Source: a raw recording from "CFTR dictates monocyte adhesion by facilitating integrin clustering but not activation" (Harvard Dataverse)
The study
The authors ask how the chloride channel CFTR, mutated in cystic fibrosis, affects monocyte adhesion and the integrins that support it. Monocytes were recorded under flow on three days, with or without the chemokine CCL2 and with 0, 10 or 50 µM CFTR inhibitor.

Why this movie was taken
It is one of many fields recorded to compare monocyte behaviour between treatments. This field has no inhibitor and, inferred from its folder label, no CCL2. The monocyte source is not recorded for this assay; other folders use human blood monocytes. The paper describes a chamber coated with P-selectin and ICAM-1. 'Adherence' names the assay, not the state of each cell. The image is greyscale transmitted light with DIC-like relief; nothing is fluorescent and integrins are not labelled. Dark bands at top and bottom appear to be the channel walls. Single panel, 512 x 512 pixels, about 0.97 µm per pixel (inferred); 30 raw frames, 0.1 s apart (inferred), 0 to 2.9 s, with fixed contrast and no registration or shading correction. Shear stress and time since flow began are unknown; no addition during the movie is recorded. Cell density differs between fields.

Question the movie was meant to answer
How do individual monocytes behave on the coated surface under flow over about 3 s, without CCL2 or CFTR inhibitor?

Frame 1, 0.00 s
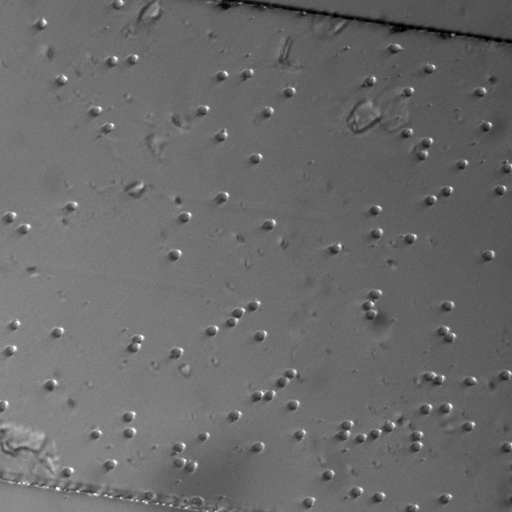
Monocytes lie scattered across the floor of a flow chamber that stands in for an inflamed vessel wall, its coating of P-selectin and ICAM-1 replacing the endothelium. In leukocytes generally, PSGL-1 on the microvilli forms brief, load-bearing bonds with P-selectin, so a cell tethers and rolls as bonds form at its front and break at its rear. Arrest usually needs the integrins LFA-1 or Mac-1 to shift to a high-affinity shape that holds ICAM-1, a switch that chemokines such as CCL2 trigger within seconds or less. With no CCL2 and CFTR unblocked, this field probes baseline behaviour: whether cells roll, pause, hold or let go.

Roughly ninety cells share the focal plane near the coated floor, each about 11–12 µm across, as expected for monocytes. Nearly all are round and compact, with no broad lamellipodia, so they have not visibly spread or begun to crawl. Many are single, but others sit in pairs and short strings; tethered cells can catch passing ones, though chance contact or clumping before entry would look similar. One frame cannot separate rolling cells from arrested or merely settled ones, nor show integrin state; displacement over the next 3 s will test the first.

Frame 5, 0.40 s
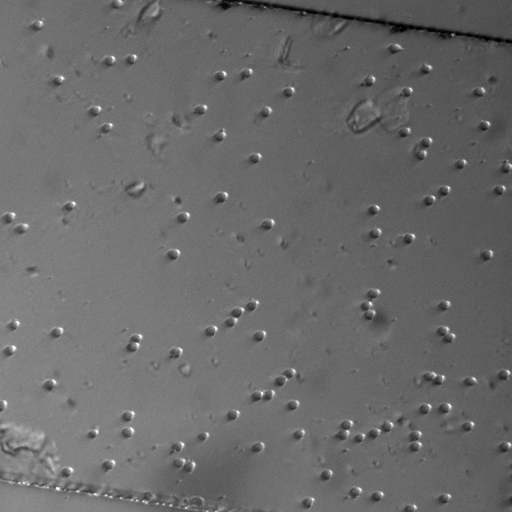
Most monocytes are now creeping in one common direction along the channel while marks on the floor stay put, so the motion is theirs and not stage drift. Over 0.4 s many advance about 1–2 µm and the fastest about 4 µm, or roughly 3–10 µm/s. Such slow travel by round cells fits rolling, probably on PSGL-1–P-selectin bonds that form and break under load, although rotation is not resolved here. Neighbours differ: some cells, including a touching pair, barely move while others nearby advance several micrometres. This probably reflects differences in bond number and timing, and 0.4 s cannot tell a pause from integrin-supported arrest.

One single monocyte near mid-channel lets go. It is sharp at 0.00 s; at 0.10 s a pale remnant at its site leads into a streak about 110 µm long, and by 0.20 s the site is empty and the streak continues downstream for at least 200 µm. Having most likely lost its last bonds, the cell reached roughly 2 mm/s within about 0.2 s, hundreds of times faster than its bound neighbours creep. Two similar cell-width streaks at 0.00 s, away from this cell's path, show that unattached cells are also passing over the field without being caught.

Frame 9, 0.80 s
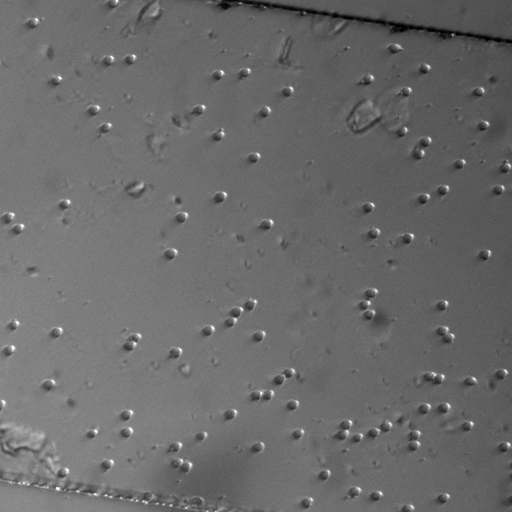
Nearly all the monocytes keep their hold on the coated floor and go on creeping downstream, with no clear loss like the one seen earlier, so letting go is rare on this timescale. Most advance only about 1–2 µm in 0.4 s. A few run faster, covering about 5 µm (12–14 µm/s), while one touching pair and a single cell near it hardly move.

Speed also varies within a cell: one of the faster monocytes inches forward until 0.50 s, then lurches about 4.5 µm by 0.70 s and slows again. That stop-and-go pattern fits rolling in which a load-bearing rear bond, probably PSGL-1–P-selectin, breaks and the cell lurches until new bonds catch it. In neutrophils rolling on P-selectin, breaking of a single tether produces just such a forward jump (PMC4928115).

In another touching pair, one cell advances about 3 µm and its partner about 1–2 µm, so the pair swivels without separating. The two cells are therefore probably held by separate floor bonds. The stalled cells could be integrin-held or supported by more selectin bonds; the movement alone cannot distinguish these.

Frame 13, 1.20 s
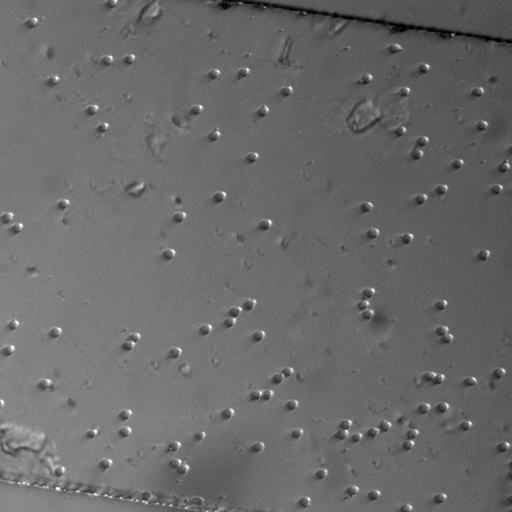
The monocytes keep creeping downstream with no clear detachment, so the bonds to the floor are still being replaced about as fast as they fail. Most cells advance about 1–2 µm, while a few single ones cover about 4–5 µm (10–12 µm/s). One of these runners, in the lower part of the channel, creeps less than 2 µm until 1.10 s and then jumps roughly 3 µm in a single 0.1 s step. Seen again in another cell, the stop-and-go pattern strengthens the case for rolling in which a few bonds carry the load.

Contact between cells does not force them to move together: in one touching pair a monocyte advances about 5 µm and its partner about 2 µm, again suggesting separate floor bonds.

The stalled pair and the single cell near it have now held nearly still for about 1.2 s, apart from a slip of less than 1 µm by one of the pair. They probably have more or longer-lived bonds, perhaps including some ICAM-1 binding by integrins at baseline, but persistent selectin bonds or nonspecific sticking remain possible.

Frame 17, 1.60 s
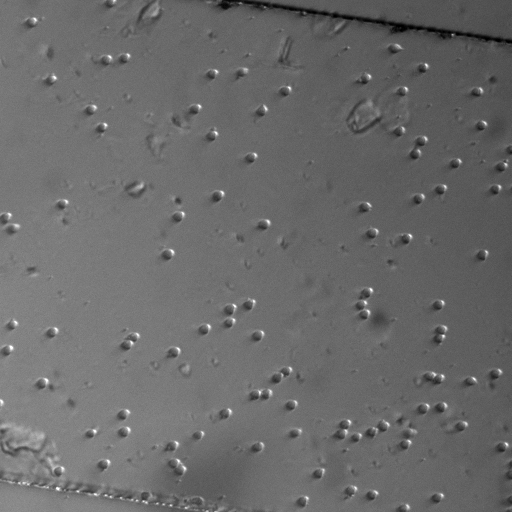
Neighbouring monocytes are being rearranged as each follows its own floor bonds. In a touching pair, one monocyte advances only about 1 µm while its partner swings about 8 µm downstream around it. Most of the swing comes after 1.40 s and blurs the moving cell, as expected if a restraining bond failed; in rolling neutrophils, a cell pivots when a tether breaks and an off-centre one takes the load (PMC4928115). In a loose group of three, one cell advances about 5 µm, widening an existing gap to its upstream neighbour while passing close beside the third cell. The two separating cells were already about 16 µm apart, so this reports differing floor bonds rather than the strength of cell-cell adhesion.

Most other monocytes still advance about 1–2 µm. None is clearly lost, but one cell in another touching pair turns faint and smeared at 1.60 s. It may be lurching or starting to detach, and the next position should decide.

The stalled pair and the single cell near it have now held for about 1.6 s under flow that moves their neighbours. This strengthens the case for firmer attachment, though not specifically for integrins. Another monocyte near the channel wall also stays put, tapering upstream, possibly along a stretched tether.

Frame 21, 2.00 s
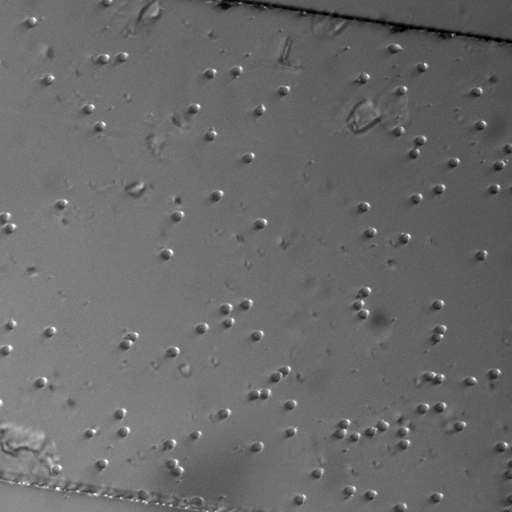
The monocyte that was smeared at 1.60 s has been caught again, so that blur was a lurch rather than the start of detachment. It sits sharp by 1.70 s, about 6 µm downstream of its place at 1.50 s, swung around a partner that has advanced only about 1 µm, and then slows, creeping a further 3 µm by 2.00 s. Most likely a load-bearing bond failed and new PSGL-1–P-selectin bonds formed within about 0.1 s, though contact with the partner may also have helped hold it. The earlier lost cell shows that recapture is not guaranteed.

Most other monocytes again advance about 1–2 µm, a few reach 3–5 µm, and none clearly lets go. One single runner makes much of its roughly 5 µm advance by 1.70 s and then slows, the same stop-and-go pattern. A faint cell-width streak crosses the upper field at 1.90 and 2.00 s, so an unattached cell passes at nearly 3 mm/s without tethering; the slow travel of the others is therefore set by adhesion.

The stalled pair, the single cell near it and the tapered cell near the wall still hold, now for about 2 s. That is longer than the pauses of the lurching cells shown so far, which favours a steadier attachment whose molecular basis remains unresolved.

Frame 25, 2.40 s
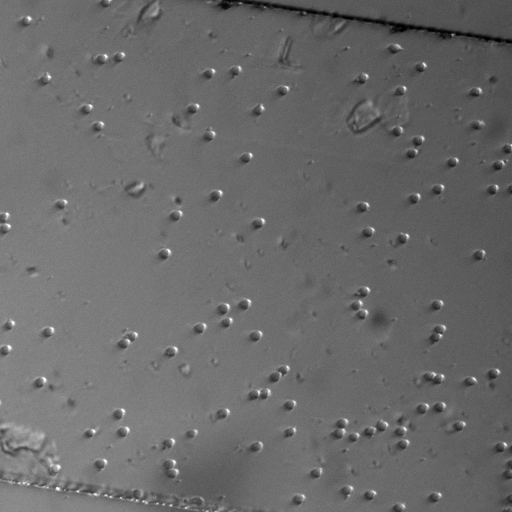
The monocytes stay in the same regime of slow, bond-limited travel: most advance about 1–2 µm and none clearly lets go, so adhesive support is still being renewed fast enough to keep them on the floor. A few run farther, reaching about 4–5 µm (roughly 10–13 µm/s). An unattached cell enters at 2.30 s and streaks across the upper field by 2.40 s at over 2 mm/s, showing again how strongly the flow would carry cells without bonds.

In a touching pair at the downstream edge of the field, one monocyte holds until about 2.10 s, then jumps by 2.30 s to end about 5 µm downstream beside a partner that barely moves. Another single cell, on the upstream side, is slow until about 2.30 s and looks smeared at 2.40 s, so it may be in mid-lurch. Both fit sudden failure of a load-bearing bond, probably PSGL-1–P-selectin; recapture of the second cell remains to be seen.

The stalled pair and the single cell near it have now held for about 2.4 s, and the tapered cell near the wall also stays. None visibly spreads, so firm holding here does not yet show the flattening that often follows integrin-mediated arrest.

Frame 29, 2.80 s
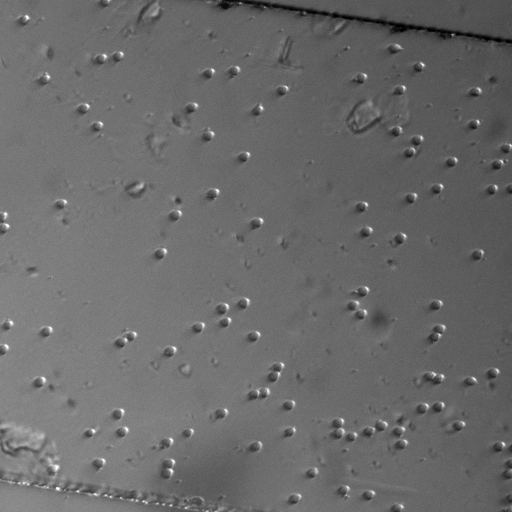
A second monocyte loses its hold, this time a single cell near the channel's lower wall, well separated from its neighbours. At 2.70 s it is already paling at its site with a smeared tail pointing downstream, so its release begins within that exposure. At 2.80 s the site is empty and a faint streak about 80 µm long lies just downstream, in line with the tail. The freed cell therefore moved at roughly 800 µm/s, over a hundred times faster than most neighbours creep. Another unattached cell, already in the stream, crosses mid-field between 2.50 and 2.70 s at about 2.6 mm/s. The freed cell is slower, as expected for one still close to the floor or side wall, where flow is slower. Few surviving bonds, probably PSGL-1–P-selectin, therefore seem to separate slow travel from abrupt release.

Elsewhere, bonds are replaced in time. The monocyte smeared at 2.40 s is sharp again by 2.50 s, so it was caught. In a mid-channel pair, one cell swings about 6 µm around its partner by 2.60 s, then holds.

The stalled pair and nearby single cell have held for about 2.8 s, still without visible spreading.

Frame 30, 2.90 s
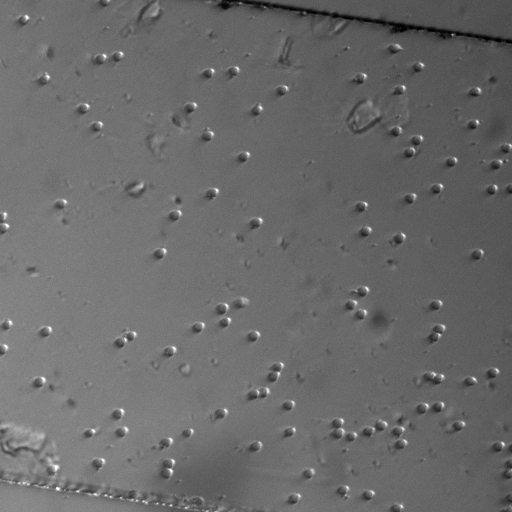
The monocytes end the movie as they began, held by bonds that mostly renew in time but sometimes fail abruptly. In this last 0.1 s most advance less than 0.5 µm. Beside a small mid-channel group, one monocyte turns pale and smeared about 3 µm downstream of where it sat sharp at 2.80 s, so its holding bond has probably just failed. Both earlier outcomes, recapture and loss, remain open because the recording stops here.

The cell freed near the lower wall is still visible as a streak about 95 µm long, continuing downstream from where its 2.80 s streak ended, so it has been carried about 180 µm in two frames without recapture. Its path crosses a single monocyte that jumps about 3 µm in the same 0.1 s (roughly 34 µm/s) yet stays sharp, so that cell is still held or already recaught. A bump could have caused the jump, but this monocyte had already sped up to nearly 2 µm per frame before the freed cell reached it, so bond failure of its own may be enough.

The stalled pair and the single cell near it have held for all 2.9 s without visible spreading. Baseline behaviour here is therefore mostly slow, rolling-like travel with rare release and a firmly held minority, whose integrin dependence this movie cannot show.

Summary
The coated floor stands in for inflamed endothelium. In other work, P-selectin supports rolling through PSGL-1, while activated integrins on ICAM-1 support arrest. Here, most monocytes stay compact and creep downstream throughout, covering about 3–25 µm in 2.9 s (roughly 1–9 µm/s; median about 11 µm). At least five unattached cells cross the field as streaks at about 2–3 mm/s, and none is caught. The slow cells are therefore held back by adhesion, and their travel fits rolling on bonds that are replaced about as fast as they fail.

Travel is uneven. Cells pause and then lurch several micrometres, as between 0.50 and 0.70 s, and blurred cells are often caught again, as by 1.70 and 2.50 s. Failure of a load-bearing bond followed by rebinding probably explains this; in neutrophils on P-selectin, tether breakage causes such jumps (PMC4928115).

Release is rare, seen in two of nearly a hundred cells. One mid-channel cell leaves its site between 0.00 and 0.20 s. Another, near the lower wall, starts to go at 2.70 s and is still streaking downstream at 2.90 s. A touching pair, a nearby single cell and a tapered cell near the upper wall hold almost still for the whole movie. Another cell smears at 2.90 s, with its fate unresolved.

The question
The movie answers this partly. Without CCL2 or inhibitor, most monocytes travel slowly and intermittently, a few hold, and very few let go. Comparing 0.00, 0.80, 1.60, 2.40 and 2.90 s shows the shared downstream movement and the stationary minority. The losses are seen at 0.00–0.20 and 2.70–2.90 s, and lurches with recapture at 1.60–1.70 and 2.40–2.50 s.

The fine pattern on most moving cells changes with distance travelled and is largely lost after about one cell diameter, while the stationary single cells keep theirs. That fits turning, but the axis and angle of rotation are not measured, so "rolling" remains an inference. Three seconds cannot separate lasting arrest from long pauses, and unlabelled cells cannot reveal integrin state. In neutrophils, P-selectin alone can activate β2 integrins locally within a second (PMC9692129), so slow travel without CCL2 need not be purely selectin-borne. One field also says nothing about the effects of CCL2 or CFTR inhibition. Another untreated field from the same day creeps about half as fast, so fields vary.

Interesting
1. Touching monocytes swivel around each other, as in the pair that rearranges between 1.20 and 1.60 s. Each probably has its own floor bonds, and a held cell might help catch its partner. The swivelling is clear; assistance is a guess. Compare detachment of paired and single cells, with PSGL-1 or L-selectin blocked.

2. Three stationary cells lie within about 40 µm of each other while others nearby move. They may share a dense or sticky patch of coating, or be pre-activated. Holding is clear, but the cause is not. Map fluorescent P-selectin and ICAM-1, record longer, and add β2-integrin-blocking antibody or EDTA.

3. A monocyte in the upper channel keeps a small knob on the same lateral side while moving about 13 µm. The knob travels with the cell, so it is not a mark on the floor. It could lie near the rolling axis, or this cell could be sliding; it could be a membrane projection or attached debris. I am confident it persists, but unsure what it is. Fast, high-magnification imaging with membrane label would measure rotation.

